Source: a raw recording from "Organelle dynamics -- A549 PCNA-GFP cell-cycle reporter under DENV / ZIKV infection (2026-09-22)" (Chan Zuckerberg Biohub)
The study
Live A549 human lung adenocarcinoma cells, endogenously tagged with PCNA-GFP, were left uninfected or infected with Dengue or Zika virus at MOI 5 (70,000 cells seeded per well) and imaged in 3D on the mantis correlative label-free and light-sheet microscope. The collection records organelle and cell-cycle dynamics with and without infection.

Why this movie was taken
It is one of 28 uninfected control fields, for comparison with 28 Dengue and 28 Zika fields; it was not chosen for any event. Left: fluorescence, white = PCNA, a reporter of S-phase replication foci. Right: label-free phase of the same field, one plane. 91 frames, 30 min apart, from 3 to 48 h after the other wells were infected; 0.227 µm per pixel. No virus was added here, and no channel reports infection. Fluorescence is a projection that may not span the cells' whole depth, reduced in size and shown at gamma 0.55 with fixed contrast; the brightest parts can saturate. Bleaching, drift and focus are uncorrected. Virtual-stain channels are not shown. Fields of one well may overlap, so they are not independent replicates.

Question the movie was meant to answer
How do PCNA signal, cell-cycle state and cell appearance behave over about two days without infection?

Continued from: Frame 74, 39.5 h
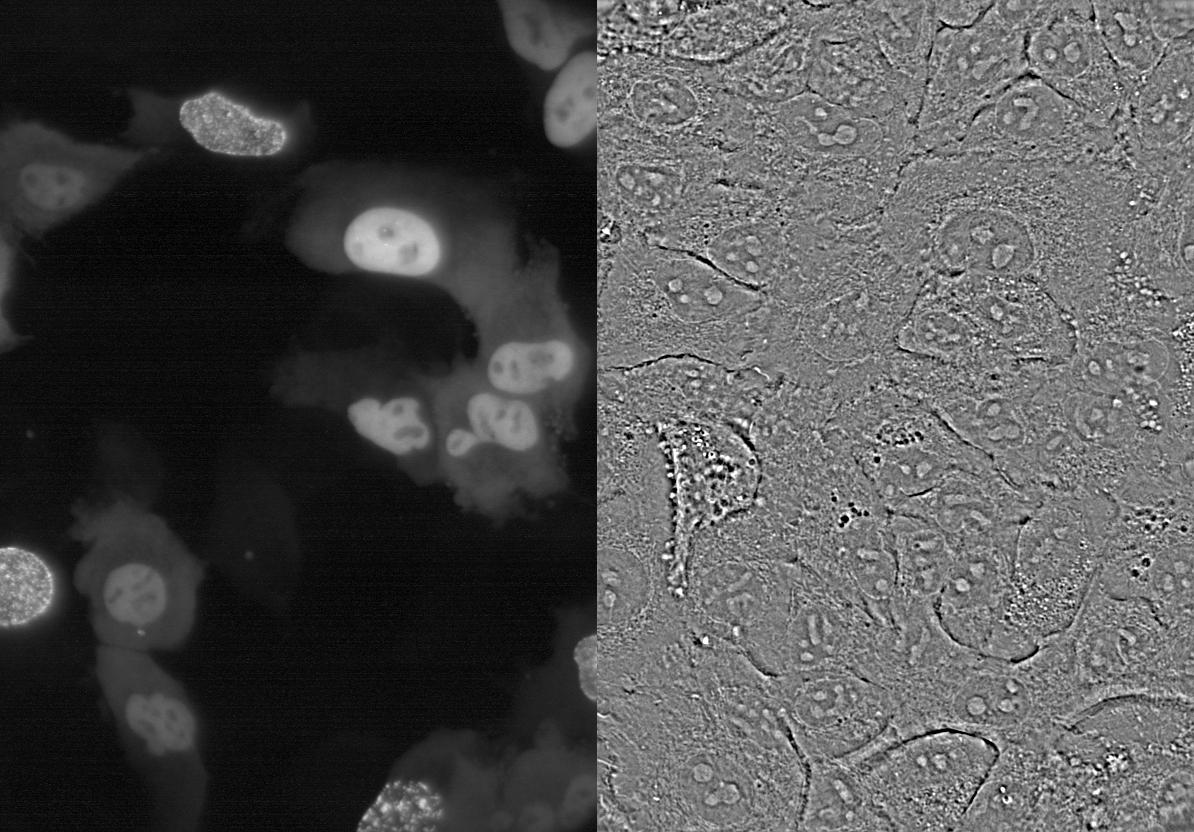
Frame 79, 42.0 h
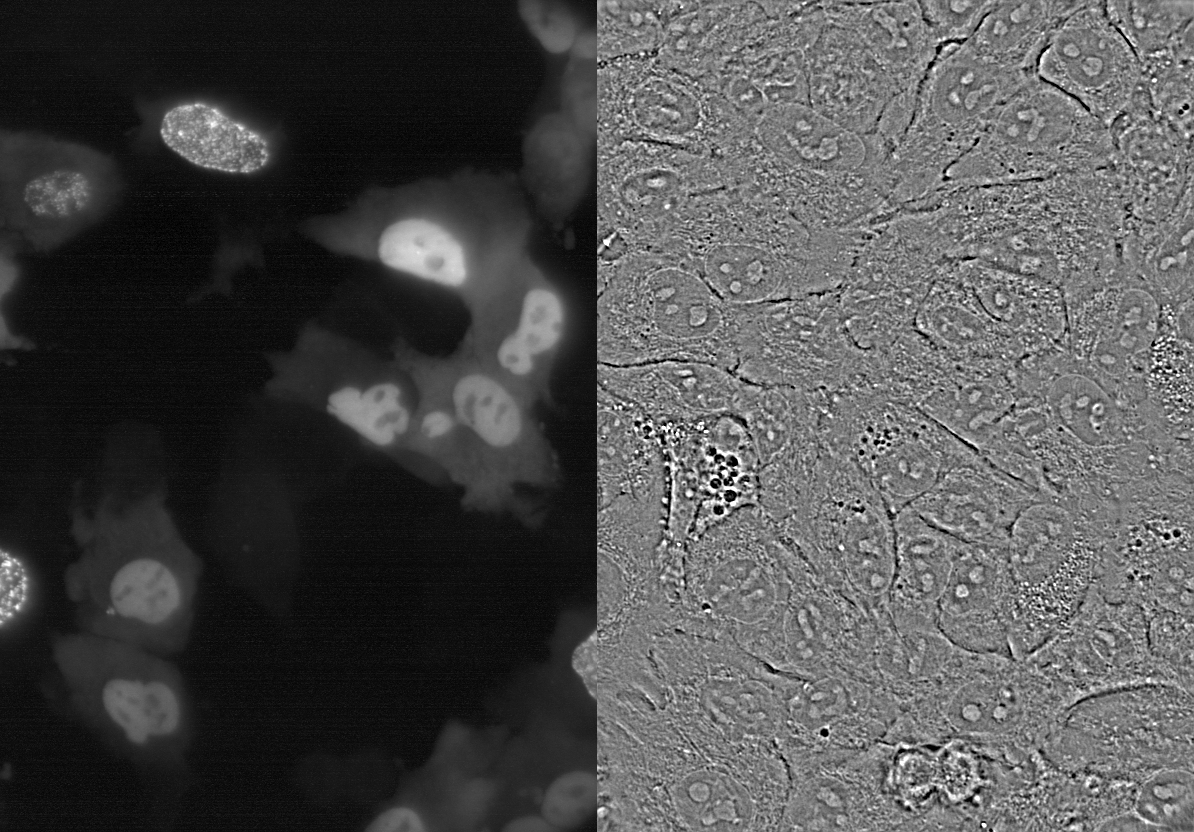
The next cell cycle starts while the previous one is still finishing elsewhere. The dim cell at the left edge of the field is at most faintly grainy at 41.5 h and full of foci at 42.0 h, another rapid entry into S phase. It stays in view from its birth as a daughter of the free-edge cell at 36.5 h, so its G1 lasted only about 5.5 h, far less than the 17 h or more that its mother needed.

The G2 nucleus farthest from the free edge loses its nuclear PCNA between 40.5 and 41.0 h as the cell rounds, so it probably enters mitosis after almost 4 h of G2; daughters are not yet clear. Its neighbour with strong cytoplasmic PCNA remains in G2 after 4.5 h.

The newest entrant gathers larger clusters after 12.5 h of S phase, as does the nucleus cut by the field edge below. The coarse-focus nucleus at the lower edge is smooth by 41.0 h, probably in G2; nearby, a cell without evident PCNA becomes a round pair by 42.0 h. In the middle of the sheet, another pulls in at 40.5 h around a plate-like band and re-spreads by 41.0 h, probably dividing.

The small PCNA-positive body tapers into a neck toward the daughter nucleus at 40.0-40.5 h. It dims at 41.0-41.5 h and recovers by 42.0 h, perhaps a brief envelope leak or a focus change. The long-blebbed cell accumulates large round inclusions, perhaps vacuoles or lipid droplets, suggesting stress.

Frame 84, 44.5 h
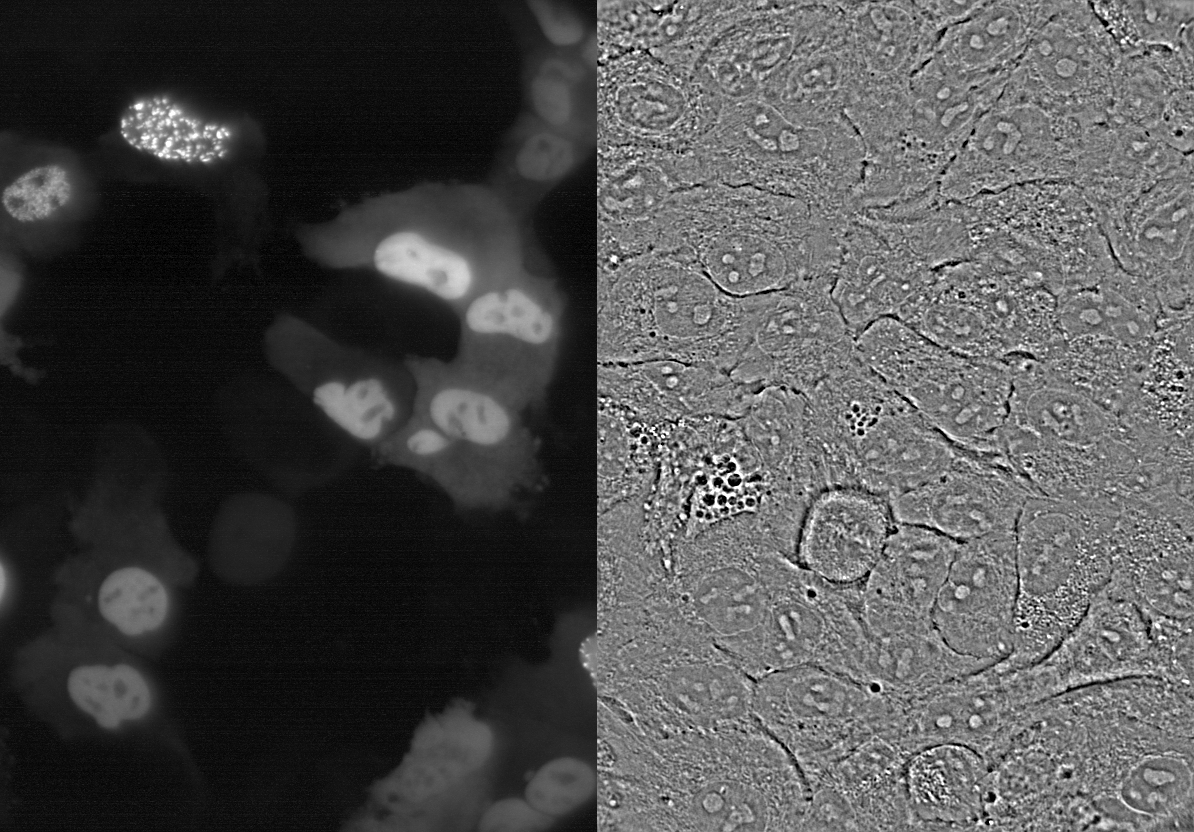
The newest upper S-phase entrant reaches late S about 15 h after it began. Its fine pattern gives way to separate, larger and brighter foci between 43.0 and 44.5 h, as expected when clustered late-replicating chromatin takes over. The lower pair's later cell, now only a sliver at the field edge, loses its coarse foci between 43.5 and 44.0 h, an S phase of about 16 h. The dim left-edge nucleus, 2.5 h in, changes to a brighter, denser speckle around dark nucleoli, repeating the early-S course.

At the lower edge, a smooth nucleus, probably the one in G2 since about 41.0 h, disappears by 43.5 h as its cell rounds and PCNA disperses through it. The cell is ragged by 44.5 h, fitting mitotic exit, although daughters are unclear. A faintly fluorescent cell in the middle of the sheet rounds up between 44.0 and 44.5 h, probably entering mitosis. Near the upper right edge, two dim nuclei emerge from diffuse PCNA, probably the missing daughters.

The cell with strong cytoplasmic PCNA stays smooth and undivided after 7 h, an unusually long G2 here. The small PCNA-positive body tapers toward its neighbouring nucleus through 43.0-44.0 h and lies against it at 44.5 h, favouring a necked bud over a free micronucleus.

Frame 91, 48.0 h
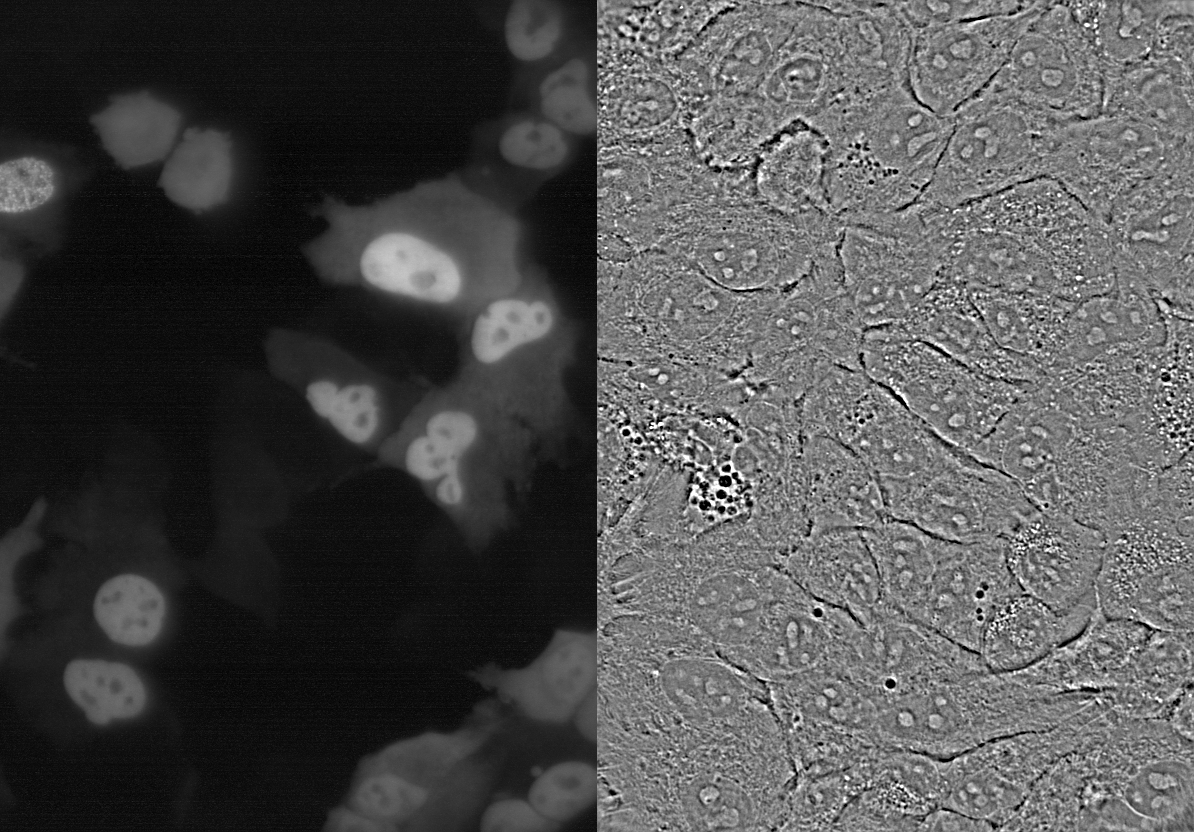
The newest upper S-phase entrant completes its cycle. Its many late foci drop to a few by 45.0 h and PCNA is essentially smooth by 45.5 h, so S phase lasted about 15.5-16 h. After some 2 h of G2, the cell is round at 47.5 h with PCNA dispersed around a dark band, probably the metaphase plate, and by 48.0 h it is two daughters with PCNA still throughout. These timings resemble the first S-phase cell's.

The faintly fluorescent rounded cell splits by 45.0 h, confirming mitosis, and another pair appears nearby at 47.0 h; both re-spread within about an hour. The left-edge nucleus still replicates after 6 h, while earlier daughters remain focus-free, consistent with G1. The cell with strong cytoplasmic PCNA stays smooth after 10.5 h, suggesting G2 delay or arrest, cause unknown.

The small PCNA-positive body stays joined by a narrow neck to an increasingly lobed nucleus, which strengthens the reading of a nuclear bud. The vacuolated long-blebbed cell persists. Uninfected cells thus still cycle at 48 h, even in a closed sheet.

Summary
PCNA clamps load onto replicating DNA and are released afterwards, so each labelled nucleus reports its own progress through the cycle. Early on (3-15 h), labelled cells divide at 4.5 h and near 9 h, and most labelled nuclei stay smooth, many in what proved to be G1. Eight tracked cells then enter S phase within about one frame each, at 16.0, 16.5, 19.5, 20.0, 21.5, 24.0, 28.0 and 29.5 h. Intense foci give way to finer speckle, then rim foci in some, then larger clusters that release PCNA at 32.5-45.5 h. Those eight S phases last about 13.5-17 h. Five of the cells are then followed until they round after 1.5-4 h of G2, and clear or probable daughters follow each. PCNA disperses at mitosis and is re-imported as cells re-spread. Cells without evident PCNA divide throughout, several within a frame or two. The sheet meanwhile closes its internal gap by 20.5 h and its edge gap by about 32.5 h, and division continues.

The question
This movie answers it partly. Without infection, cells keep cycling asynchronously for 45 h: PCNA is smooth in most labelled nuclei at 3.0 h, the first new S-phase nuclei are full of foci by 17.5 h, most labelled nuclei replicate at 30.0 h, late clusters and new daughters coexist at 37.0 h, and a fresh division appears at 48.0 h. One daughter born at 36.5 h is replicating again at 42.0 h. In phase, cells round, bleb, re-spread and become a closed sheet with intact-looking nucleoli; the long-blebbed cell is the clear exception. The limits are one small field, about ten labelled cells, many unlabelled ones, and cells leaving the field. Smooth PCNA separates G1 from G2 only when history is known. Rates, and any viral effect, need the other fields.

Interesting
1. G1 varies far more than S phase. G1 lasts about 5.5 and 7 h in two cells followed from birth but 15 and 25 h in two sisters, and one mother took at least 17 h where its daughter took 5.5 h. S phase stays within 13.5-17 h. TP53 wild-type lung cancer cells can pause in p21-dependent quiescence (PMC11876327), so some of the long G1s may be such pauses; that is a guess. Test with a p21 or CDK2 reporter in the same cells.

2. S phase is long. PCNA imaging in HeLa gave 7.2 h (PMC3447815), and a cell in another field of this well also takes about 15.5 h. Tagged PCNA, imaging light, crowding or the cell line might explain it. The durations are fairly secure, the cause is not. Compare EdU pulse-chase timing in untagged and unimaged cells, and vary light dose.

3. Nuclear shape and replication may be linked, but not simply. One lobed nucleus shows no foci for 45 h, although the projection could miss some, and two daughters born near 36 h become lobed, one with a necked bud. A lobed nucleus in another control field does replicate, so lobing alone does not block S phase. Test with chromatin and lamin markers in 3D, plus p53/p21 staining.

4. One cell stays smooth for 10.5 h after observed S phase, against 1.5-4 h in five others. Its G2 delay is well supported, though slipping into a G1-like state without mitosis is possible. Replication damage is one candidate cause. Stain for γH2AX and cyclin B1, and test release with a CHK1 or WEE1 inhibitor.

